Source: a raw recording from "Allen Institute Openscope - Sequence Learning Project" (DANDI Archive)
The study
Head-fixed mice on a running wheel passively watch three 2 s greyscale natural movie clips (A, B, C) while four visual cortical areas are imaged by two-photon microscopy, to ask whether cortical neurons come to predict a learned sequence. Sessions with clips and grey screen in random order come before and after training in the fixed order A-B-C.

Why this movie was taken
It is one of many recordings, an unselected excerpt about 6 min into a training session (repeats 65-75 of 500; two earlier training sessions on record). Awake female mouse 703102, 141 days old, Cux2-CreERT2;Camk2a-tTA;Ai93, has GCaMP6f in upper-layer excitatory neurons (brighter when a cell fires). Anteromedial visual cortex (AM), one plane, 173 µm deep. Left: fluorescence. Right: same field as dF/F against each pixel's median in this clip, black 0%, white +69%; brief flickering speckle is noise. 142 frames, about 0.42 s apart (4 raw frames averaged), 0 to 59.32 s; 1.19 µm per pixel. B is on screen at 0 s; C starts at 0.8 s, A at 2.8 s, B at 4.8 s, then each repeats about every 6 s, with no gaps. Mean running speed is 0 cm/s throughout. Motion-corrected, cropped, shrunk and smoothed; fast events are blurred, and sustained activity can be hidden in dF/F. The picture may be rotated or mirrored.

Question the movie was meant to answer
Which cells, if any, change in brightness, when and where, and is there any consistent relation to the clip on screen?

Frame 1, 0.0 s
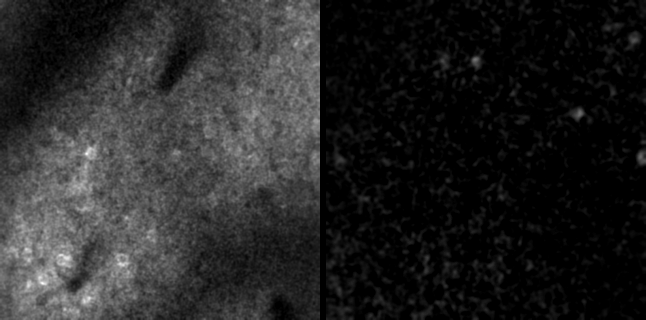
These are upper-layer excitatory neurons in AM, a higher visual area that receives input from primary visual cortex and other areas, and exchanges signals with neighbouring pyramidal cells and local inhibitory cells. Only the Cux2-lineage excitatory cells carry GCaMP6f, so inhibition is invisible here. When a cell fires, calcium enters through voltage-gated channels and the cytosolic indicator brightens within a fraction of a second, then fades over roughly a second. Several somata near a small vessel appear as rings because the indicator is kept out of the nucleus; the haze between cells is mostly unresolved dendrites and axons. Blood vessels make the dark streaks and probably the broad shadows, where activity would be harder to detect.

The experiment asks whether repeated A-B-C order shapes firing, through clip-driven responses or perhaps anticipation of the next clip. Now, about 1.2 s into B with the mouse stationary, the population is sparsely active: only about five compact, soma-sized spots exceed their own medians, all in the half of the field away from the ring-shaped cells, and one is cut by the field edge. The bright rings are near baseline in dF/F, so their brightness probably reflects high indicator content or sustained calcium. One frame cannot tie the active cells to B; recurrence across repeats will test that.

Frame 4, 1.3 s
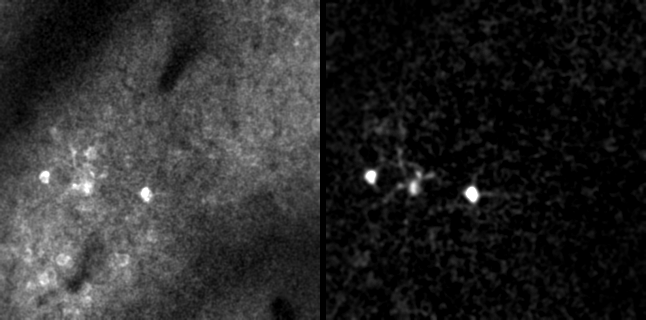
Three neurons on the side of the field nearer the ring-shaped cells fire strongly and together about half a second after C replaces B. All three were at baseline when C began, then brightened within one 0.4 s step, two of them past +69%. So large and abrupt a calcium rise probably reflects a burst of several spikes. The middle cell also lights up thin branches radiating from its soma, most likely dendrites where back-propagating action potentials open calcium channels; local dendritic spikes or other neurons' processes could contribute.

Meanwhile, most cells active at the start had faded by 0.4 s, the edge cell dimmed only after C began, and a few others flickered weakly. The ring-shaped cells stay near baseline, so activity moved between small, different groups.

Shared visual drive from C's onset fits this timing, and running is excluded, but arousal or spontaneous co-firing is not. The next C onset, near 6.8 s, tests whether these three respond again.

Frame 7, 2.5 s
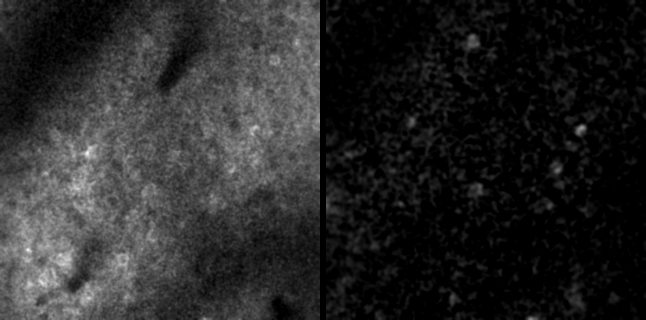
The synchronous burst after C's onset is over, and the three neurons stopped at different times. The middle cell and the one farthest from the field edge fell steeply within 0.4 s, while the edge-side cell stayed past +69% at 1.7 s before fading by 2.5 s. GCaMP6f decays in a few tenths of a second, so the first two probably stopped spiking soon after the peak and the third fired longer or took in more calcium. The middle cell's branches dimmed along with its soma, as expected if back-propagating spikes had loaded them.

Just beside one of the faded neurons, a larger, ring-shaped soma brightened at 2.1 s and was still dimly lit at 2.5 s. Its slight offset, with the edge-side cell unmoved, suggests a separate neighbour. Late in C, activity is weak and scattered, and most of the faint cells differ from one frame to the next. The ring-shaped group near the vessel remains at baseline. Whether this order is C-specific still needs the next repeat.

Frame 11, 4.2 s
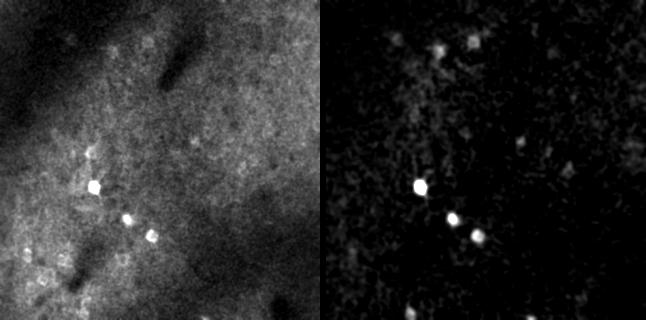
Midway through A, a fresh group of neurons is recruited in sequence rather than all at once. About 0.6 s after A replaces C, one cell in the far half of the field is modestly active. By 3.8 s a central neuron flashes as that cell fades, and two neurons lying in a row toward the ring-shaped group begin to brighten. At 4.2 s those two have climbed further, and a third in the row has jumped from barely visible to past +69%, while the central cell is already dim. The row cells' continued rise implies spiking that outlasted one 0.4 s step; the central cell probably fired one brief burst.

Visual latency in mouse cortex is roughly 0.1 s, so activity 1.0 to 1.4 s into A probably follows something within the clip rather than its onset. Spontaneous co-firing, arousal or early anticipation of B also remain possible. One cell far from this row was lit before A began and persists, so it is not simply A-triggered. Recurrence near 9.8 to 10.2 s would support clip drive.

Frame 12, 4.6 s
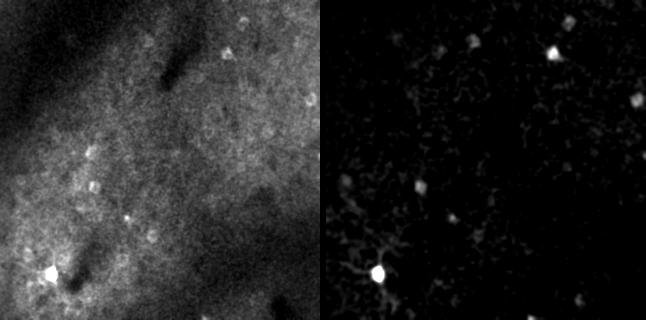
The row of neurons that fired midway through A has largely stopped, and activity has passed to a different set. All three fell steeply within 0.4 s: the cell that was brightest keeps a modest signal, the middle one a trace, and the one at the other end is almost at baseline. That suggests spiking ended shortly after 4.2 s, leaving residual calcium to clear.

One neuron within the ring-shaped cluster by the vessel has meanwhile jumped from baseline past +69%, with its nucleus no longer distinguishable in the glare. Faint branches run outward from its soma, most likely proximal dendrites loaded by back-propagating spikes. So at least one cell in this previously quiet cluster can burst strongly. Across the field, three more cells brighten, one strongly.

This is nominally 1.8 s into A, just before B. Late-A drive, spontaneous firing or anticipation could all explain it, and averaging across raw frames leaves B's earliest response hard to exclude. Recurrence near 10.6 s would favour a sequence-locked response.

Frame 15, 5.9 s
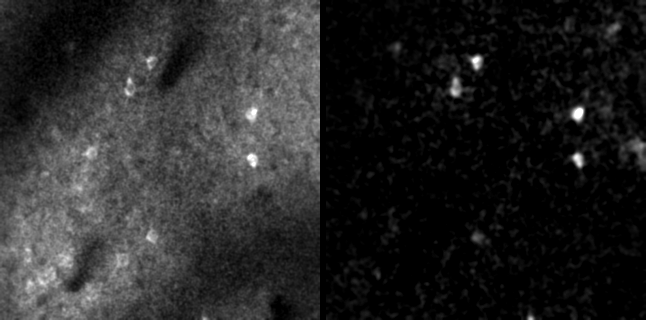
AM's activity passes from cells active around the A-to-B switch to a group recruited in steps during B. At 5.0 s, about 0.2 s into B, the bursting neuron in the ring-shaped cluster is still past +69%, though its branches have already dimmed. Thin dendrites probably clear calcium faster, and display saturation may hide a falling soma. That soma weakens at 5.5 s and is near baseline by 5.9 s. A neuron in the far half flashes past +69% at 5.0 s, but it was already modestly lit before B, so B's onset alone did not recruit it. The edge-side neuron that answered C at 1.3 s also fires briefly here, so it is not exclusive to C.

By 5.5 s two far-half neurons and one beside the upper vessel light up. The far-half pair climbs further by 5.9 s, when a second signal, possibly two abutting somata, joins by the vessel. Continued rise implies prolonged spiking.

This is 0.7 to 1.1 s into B. The vessel-side neuron and one of the far-half pair sit exactly where two of the opening frame's active cells were fading 1.2 s into B. The same neurons have therefore fired in mid-B on two successive repeats, which favours drive by the clip, although two repeats could still coincide.

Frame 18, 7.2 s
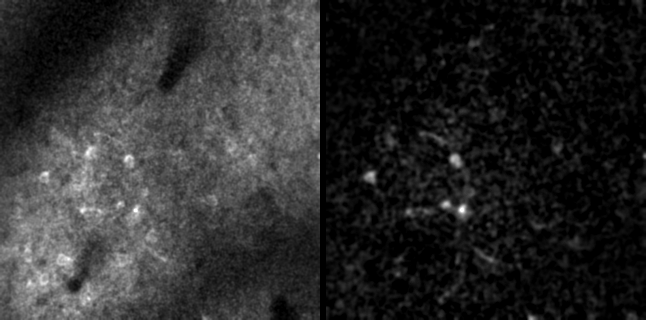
A localized network in the half nearer the ring-shaped cells becomes active just after C returns, as the B-phase group falls silent. By 6.3 s the cells beside the upper vessel had nearly faded and one far-half neuron had dropped sharply. Its partner was still past +69%, implying later or longer spiking, but was weak by 6.7 s, when a neighbour was modestly lit.

At 7.2 s, about 0.4 s into C, two separate somata and a pair of small bright spots rise from near baseline. Thin processes extend around the pair, probably dendrites of one neuron loaded with calcium by back-propagating spikes; the spots may be small somata or dendrites crossing the plane. A slight depth shift could also bring such branches into view.

Only one of the three first C responders clearly returns: the edge-side soma lights up at the same position and nearly the same phase. The second soma and the branched neuron lie elsewhere and were dark after C's previous onset. C may therefore drive the edge-side neuron repeatedly, while most of its companions change from one repeat to the next. Two repeats cannot exclude coincidence, and this neuron also fired once early in B.

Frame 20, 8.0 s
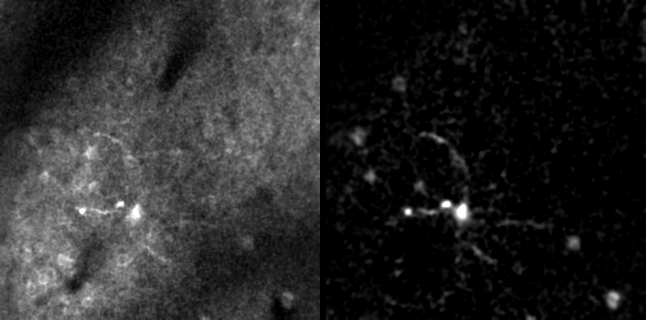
One branched pyramidal neuron fires harder about 1.2 s into C, while the cells that answered nearer C's onset fall silent. Its soma and two adjoining bright spots held roughly steady at 7.6 s, then jumped past +69% by 8.0 s, and a curved process and several fainter branches stand out around the soma. This joint rise favours one neuron with spots where dendrites bend through the plane, rather than separate small somata. Back-propagating bursts probably load the tree, perhaps aided by dendritic calcium spikes. A depth shift now looks less likely, since the ring-shaped cells stay at baseline and neighbours dim.

The edge-side soma peaked past +69% at 7.6 s and fell sharply, and the other early soma is gone by 8.0 s. Across the field, one neuron flashed and faded as another lit up.

The edge-side neuron is the one that fired after C's previous onset, so it has now peaked 0.5 to 0.9 s into C twice. The branched neuron is a newcomer: its soma stayed dark throughout the first C, well apart from the branched cell seen then. C's early part thus recruits at least one repeating neuron, and the branched cell's burst has another trigger or depends on network state.

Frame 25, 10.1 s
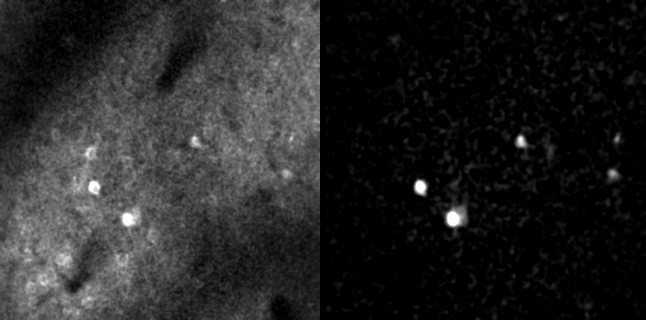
AM's activity narrows to one sustained neuron across the C-to-A switch, then neurons from the previous mid-A group return. A neuron near the branched cell, at most faintly lit at 8.0 s, jumps past +69% by 8.4 s, before A starts, and is still bright at 10.1 s. Lasting 1.7 s, this probably reflects repeated spiking, or slow clearance of a very large calcium load. It sits where the brightest cell of the 4.2 s row was, so that neuron also fires outside A.

The branched neuron's spots and dendrites dim sharply by 8.4 s, while its soma lingers past 9 s. Thin branches probably clear calcium faster because of their high surface-to-volume ratio.

A's onset recruits no obvious new cell. At 9.7 s a soma abutting the branched neuron begins to glow, and by 10.1 s, 1.3 s into A, it is past +69%. It is the middle cell of the earlier row, rising at the same phase as before, and the central neuron that flashed at 3.8 s fires with it, along with a weaker far-half cell. The third row cell stays dark. Two neurons therefore repeat in mid-A, which supports drive by something within the clip rather than by its onset.

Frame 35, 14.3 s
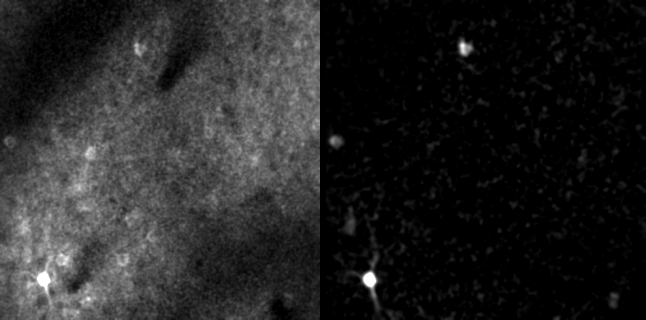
AM repeats its late-A and mid-B responses with the same cells, then falls almost silent until late in C. At 10.5 s, still 0.3 s before B, the cluster neuron that burst at 4.6 s is already past +69% at the same position, with a dendrite lit. The far-half neuron that flashed at 5.0 s accompanies it again. Both stay bright at 10.9 s and fade by 11.4 s. The start before B points to late-A drive or anticipation of B, not to B's onset.

At 11.8 s, 1.0 s into B, the vessel-side neuron and the upper of the far-half pair fire as they did at 5.9 s, more weakly, and two other far-half cells join. This third mid-B response favours drive by the clip, with variable strength.

Little stands out from 12.2 to 13.5 s, and C's onset recruits no strong cell, so the early-C response is unreliable. Low excitability or inhibition could gate it.

By 14.3 s, 1.5 s into C, a different cluster neuron bursts past +69%, its proximal dendrites probably loaded by back-propagating spikes. It lies about 12 µm from the late-A cell, which is dark, so the two are separate neurons. A second vessel-side cell, about 22 µm from the mid-B one, and a dimmer edge cell join it.

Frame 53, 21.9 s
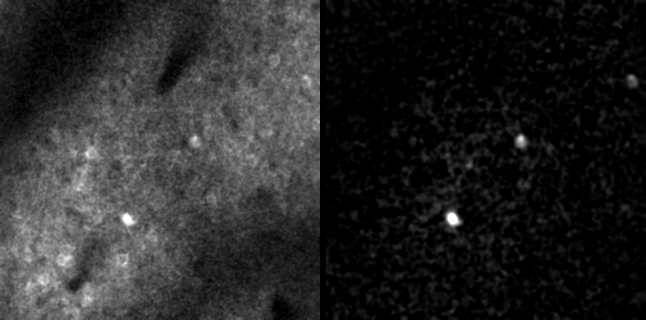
AM runs through the sequence with a recurring cast of neurons. At 16.0 s, 1.2 s into A, the neuron just outside the ring cluster fires in mid-A for a third time. As it fades at 16.4 s, the late-A cluster neuron rises, peaks past +69% at 16.8 s and is at baseline by 18.1 s. It sits exactly where it burst at 4.6 and 10.5 s, so one cell has fired at three successive A-to-B switches, starting before B. Late-A features or anticipation of B could drive it; fixed order makes these hard to separate. Its far-half companion is now weak.

The vessel-side neuron fires past +69% at 17.7 s, 0.9 s into B, its fourth mid-B response, with little from the far-half cell. The edge-side C neuron, absent from the previous C, returns at 19.8 s, 1.0 s into C. At 20.2 s the late-C cluster neuron and the edge cell brighten together, as at 14.3 s but more weakly.

At 21.9 s, 1.1 s into A, the mid-A neuron fires for a fourth time, and its central partner, silent at 16.0 s, rejoins. Timing within a clip is thus well preserved, while response strength and partners vary. Two far-half cells at 15.6 s are modestly active 0.8 s into A.

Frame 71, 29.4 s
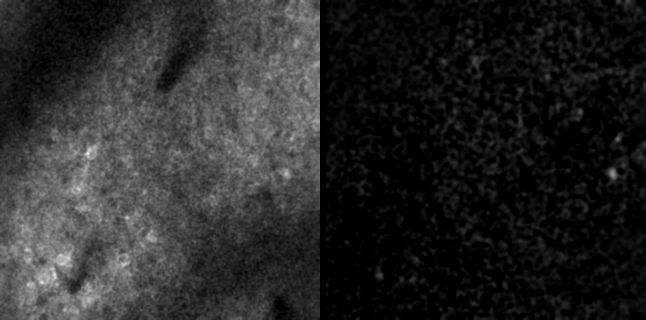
AM again plays its clip-locked responses in order. The late-A cluster neuron is past +69% at 22.7 s, nominally just before B, and still bright at 23.1 s. In the next cycle it rises at 28.6 s, peaks at 29.0 s, 0.2 s into B, and leaves only a faint residue at 29.4 s. That makes five successive A-to-B switches, each beginning near the end of A.

In mid-B, at 24.0 s, the vessel-side neuron fires strongly with its far-half companion. The edge-side neuron fires 0.4 to 0.9 s into C at 25.2 and 25.7 s, with the adjacent first-C cell and its branches weakly lit. The late-C cluster cell barely responds at 26.5 s.

The mid-A neuron brightens at 27.8 s and peaks at 28.2 s, 1.4 s into A, with a short dendrite probably lit by back-propagating spikes. This is its fifth mid-A response in five repeats; its central partner is very weak. Visual features in mid-A probably drive the pair with variable gain, and chance is now an unlikely explanation.

One large burst fits no pattern: a pyramidal cell lights with its dendrites at 26.9 s, as C gives way to A, after a weaker signal in mid-B at 24.0 s. A far-half neuron stays modestly active from 27.3 s.

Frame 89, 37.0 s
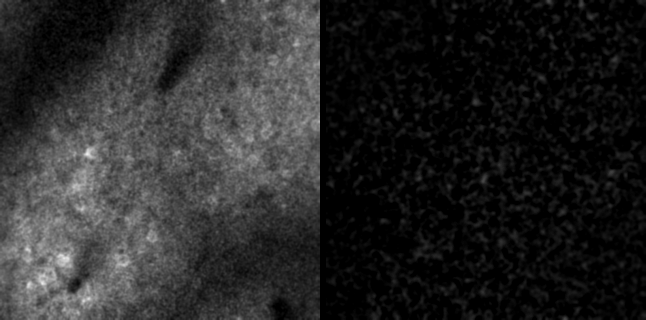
AM shows late-C, mid-A, late-A and mid-B neurons firing in turn within one cycle. The late-C cluster neuron bursts past +69% at 32.4 s, 1.6 s into C, with dendrites probably lit by back-propagating spikes and the second vessel-side cell strongly active beside the same edge cell. This repeats the 14.3 s ensemble. Its remaining signal at 33.2 s is a fading tail, not a response to A.

The mid-A neuron is past +69% at 34.1 s, its sixth repeat, and still bright at 34.5 s when the late-A cluster neuron bursts with its dendrites lit. That is nominally 0.3 s before B, so B's onset could not explain it; late-A drive or anticipation could. Both are gone by 35.8 s.

The vessel-side mid-B neuron fires at 29.9 s and again at 35.8 s, 1.0 s into B. It has now answered every B in view, while its far-half companion joins clearly at 29.9 s but only weakly at 35.8 s.

Other firing is not tied to a clip. One far-half neuron glows on and off through B, C, A and B again. A neuron of the 4.2 s row is modestly active early in C at 31.6 s and then bursts late in B at 36.2 s. By 37.0 s, 0.2 s into C, AM is almost silent.

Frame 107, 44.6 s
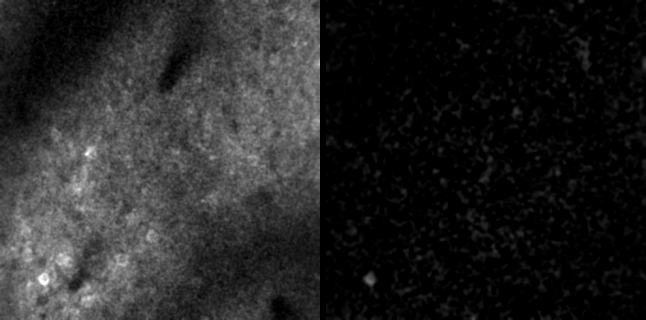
Two neighbouring cluster neurons now show clearly different clip preferences. One fires at 38.3 s, 1.5 s into C, with short dendrites lit, and again at 44.2 to 44.6 s, more weakly. It has responded late in every C since 14.3 s, though barely at 26.5 s. The other, about 12 µm away, starts at 40.4 s, before B, and bursts past +69% at 40.8 s, its seventh successive A-to-B switch. Different inputs to adjacent cells probably explain this. At 38.3 s the edge cell joins the late-C neuron, as at 14.3 s, while the second vessel-side cell is only faint.

The mid-A neuron is past +69% at 40.0 s and still strong at 40.4 s, its seventh repeat. A far-half neuron bursts at 39.5 s, 0.7 s into A, where it fired modestly at 3.4, 15.6 and 27.3 s. The vessel-side neuron answers mid-B again at 41.7 s, weakly.

At 42.1 s, 1.3 s into B, a pyramidal cell lights its dendrites. Its soma and branch pattern match the neuron that burst in C at 8.0 s, so that cell is not C-specific. At 43.3 s, 0.5 s into C, the edge-side neuron and the branched first-C cell fire together, as at 1.3 s, so part of the early-C group does recur.

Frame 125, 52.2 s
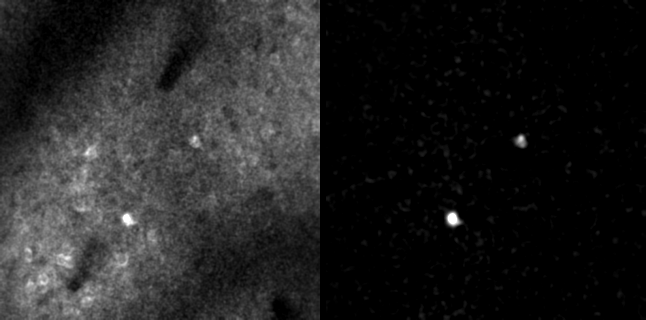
AM's mid-A and late-A neurons keep firing on every repeat. The mid-A neuron just outside the ring cluster rises at 45.9 s and passes +69% at 46.3 s, 1.4 s into A, then does so again at 52.2 s. These are its eighth and ninth responses in nine repeats, and between them it is near baseline in B, in C and at A's start. A visual feature in mid-A probably drives it, with spike number varying. A row neighbour bursts with it at 46.3 s; at 52.2 s its short dendrite lights and its central partner joins instead, so companions are less reliable.

The late-A cluster neuron fires at 46.7 s, 1.8 s into A, for the eighth successive time, though more weakly and already dark at 47.1 s. The cell lit at 47.1 s lies several cell widths away and is a different neuron, so the one-cell pattern holds.

The vessel-side neuron passes +69% at 48.0 s, 1.1 s into B, with its far-half companion. It is distinct from the vessel-side cell of the late-C ensemble, about 22 µm away. At 49.2 s, 0.3 s into C, only the branched first-C cell glows weakly. The late-C cluster neuron responds at 50.5 s, 1.6 s into C, before AM quietens as A begins.

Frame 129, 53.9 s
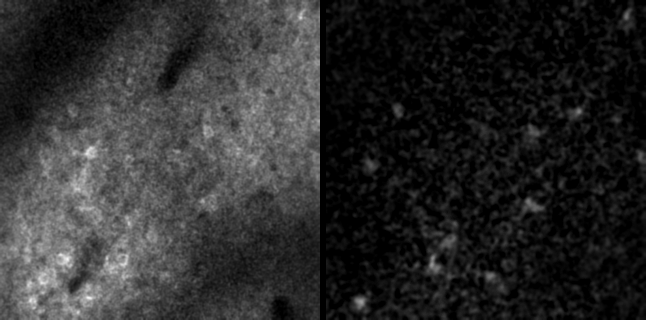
AM's activity passes from the mid-A pair to the late-A cluster neuron, which again bursts before B arrives. By 52.6 s, nominally 0.2 s before B, the central partner is dark and the mid-A neuron has dimmed sharply, while the cluster soma is strongly lit. It stays bright at 53.0 s and is dark by 53.4 s. It occupies the same position as the earlier A-to-B bursts, making this the ninth in nine repeats. B's onset cannot explain this start; late-A drive or anticipation could.

At 53.0 s a neuron across the field bursts with short processes lit, then fades quickly. It has not fired near B's onset before, so the burst is probably not a fixed response to that clip.

The mid-A neuron, near baseline at 53.0 s, brightens weakly at the same position at 53.4 s, 0.6 s into B. Residual calcium would not rise again, so it probably fired a few more spikes: it prefers mid-A but is not exclusive to it.

By 53.9 s only faint, diffuse signals remain, which a slight depth shift or noise could contribute to. The usual far-half B cell is weakly lit, but the vessel-side neuron, which had answered every earlier B in view, is silent, so even a highly consistent cell can miss a repeat.

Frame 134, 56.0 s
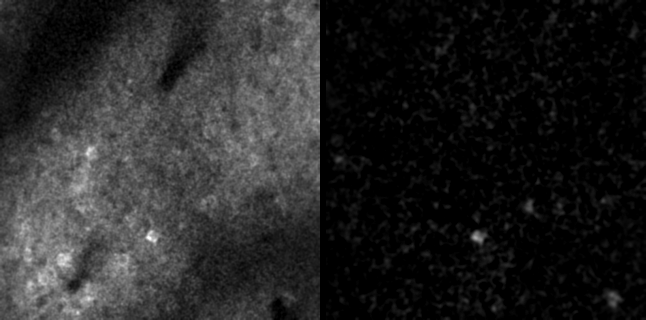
AM goes almost silent across the B-to-C switch, with only single neurons firing, and C's onset recruits no synchronous group. The faint signals of 53.9 s vanish by 54.3 s, leaving one edge cell lit. At 54.7 s, nominally 0.1 s before C, a neuron on the far side of the cluster half fires weakly with a short process glowing, probably a proximal dendrite loaded by back-propagating spikes. It lies about 13 µm from the edge-side C neuron and is a separate cell. It is dark by 55.1 s, so its activity was brief and late in B, driven by that clip, by anticipation of C or spontaneously.

At 55.1 s, 0.3 s into C, only diffuse signal appears. A central cell, the one that burst at 53.0 s, is dimly active at 55.5 s and persists. By 56.0 s, 1.2 s into C, a soma nearer the cluster brightens abruptly; it is the row neuron that has also fired in A and in late B, so it is not C-specific.

The edge-side neuron misses this C, leaving it with responses early in five of ten C clips. Early-C drive therefore looks real but intermittent, probably depending on network state, in contrast to the mid-A and late-A neurons that have answered every repeat so far.

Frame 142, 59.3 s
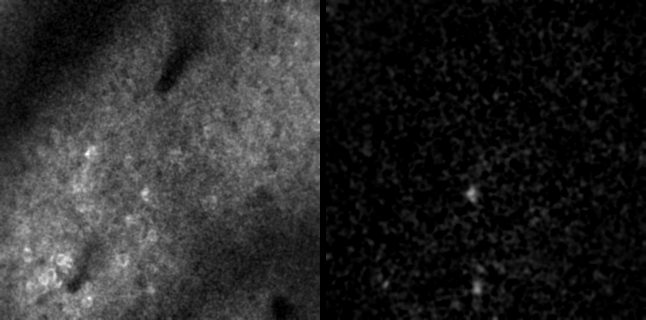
Over the last 3 s, AM repeats its phase preferences in order. At 56.4 s, 1.6 s into C, the late-C cluster neuron and the edge cell light up, with a faint signal from the second vessel-side cell, completing the same ensemble as at 14.3 s. At 57.6 s, 0.8 s into A, the far-half neuron that burst at 39.5 s passes +69% and mostly fades within 0.4 s. By 58.1 s, 1.3 s into A, the mid-A neuron fires at its usual position, its tenth response in ten repeats, this time without its central partner.

The late-A cluster neuron is already lit at 58.5 s, 0.4 s before B, and still bright at 58.9 s, also its tenth A-to-B switch in ten. It sits about 12 µm from the late-C neuron, so these are adjacent cells with different preferred moments. It is near baseline by 59.3 s, when two modestly active cells remain, one of them a first-C responder now lit early in B.

AM is therefore sparse but far from random: a few neurons mark particular moments of the clips with high consistency, others respond intermittently, and some bursts follow no clip. Within this fixed order, visual drive and anticipation remain inseparable, although the late-A neuron's start before B rules out B's onset as its trigger.

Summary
AM's upper-layer excitatory neurons work here as a sparse population that replays much of the same firing order each time A-B-C returns. Most cells stay at baseline and a few burst for one to three 0.4 s steps. Visual input, recurrent excitation and unseen inhibition probably decide which cells reach threshold. Strong bursts also light dendrites (4.6, 8.0, 14.3, 32.4 s), as expected from back-propagating spikes.

Each cycle runs through recurring neurons. An edge-side neuron fires 0.4 to 1.0 s into C on five of ten repeats. A ring-cluster neuron fires late in C on eight successive repeats from 14.3 s, weakly at 26.5 s. A neuron outside the cluster fires 1.0 to 1.4 s into A on all ten repeats. A second cluster neuron fires at all ten A-to-B switches, starting before B. A neuron by the upper vessel fires about 1 s into B on nine of ten. Quiet gaps fall around 12.2 to 13.5, 37.0 and 55 s.

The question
Answered for consistency: many cells relate clearly to the clip. Of 36 spots active at least three times, 25 were locked to the 6 s cycle (p < 0.01 when timing was shuffled within repeats). The same 6 s folding gave 0 of 28 in this mouse's random-order session a week later, as expected without a cycle. Strength and companions still vary, as in mouse V1, where natural-movie firing is well timed but variable in gain [PMC8397750].

Partly answered for prediction. Within this recording, fixed order leaves visual drive and anticipation inseparable. In the random-order session, cells at matching positions kept their moments: the late-A cell responded in all seven A clips, whether A, B or C followed, and the vessel-side cell in all seven B clips after A, B, C or grey. The mid-A cell answered about four of seven A clips. Visual content therefore probably drives them; neither the preceding clip nor B itself is needed. An expectation of B cued by A after training is not excluded, and cell matching across days is by position. Running is excluded; arousal is not.

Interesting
1. Two cluster neurons about 12 µm apart prefer different moments, late C and late A, and neither fires clearly at the other's. Like the salt-and-pepper tuning known in mouse visual cortex, this suggests different inputs to adjacent cells. Confidence: high. Test: compare phase tuning of all neighbouring pairs over 500 repeats, and in random sessions before training.

2. Some locked responses change across the minute. A far-half cell at the A-to-B switch falls from about +101% (5.0 s) to +76% (10.9 s) and +23% (17.2 s), then is absent. The late-C cell is absent from the first two repeats, then saturates the display at 14.3 s but is modest at 44.6 s. Adaptation, arousal or inhibition may set gain. Confidence: high for the change, low for cause; depth shifts could contribute. Test: relate amplitude to pupil size and repeat number.

3. Large bursts can ignore the clip. One branched pyramidal neuron fires from C into A (7.2 to 9.7 s), then only in B (42.1 s), with the same dendrites lit. Internal state or eye movements may trigger it. Confidence: high that it is one cell, low for cause. Test: align its bursts to pupil size and saccades across the session.

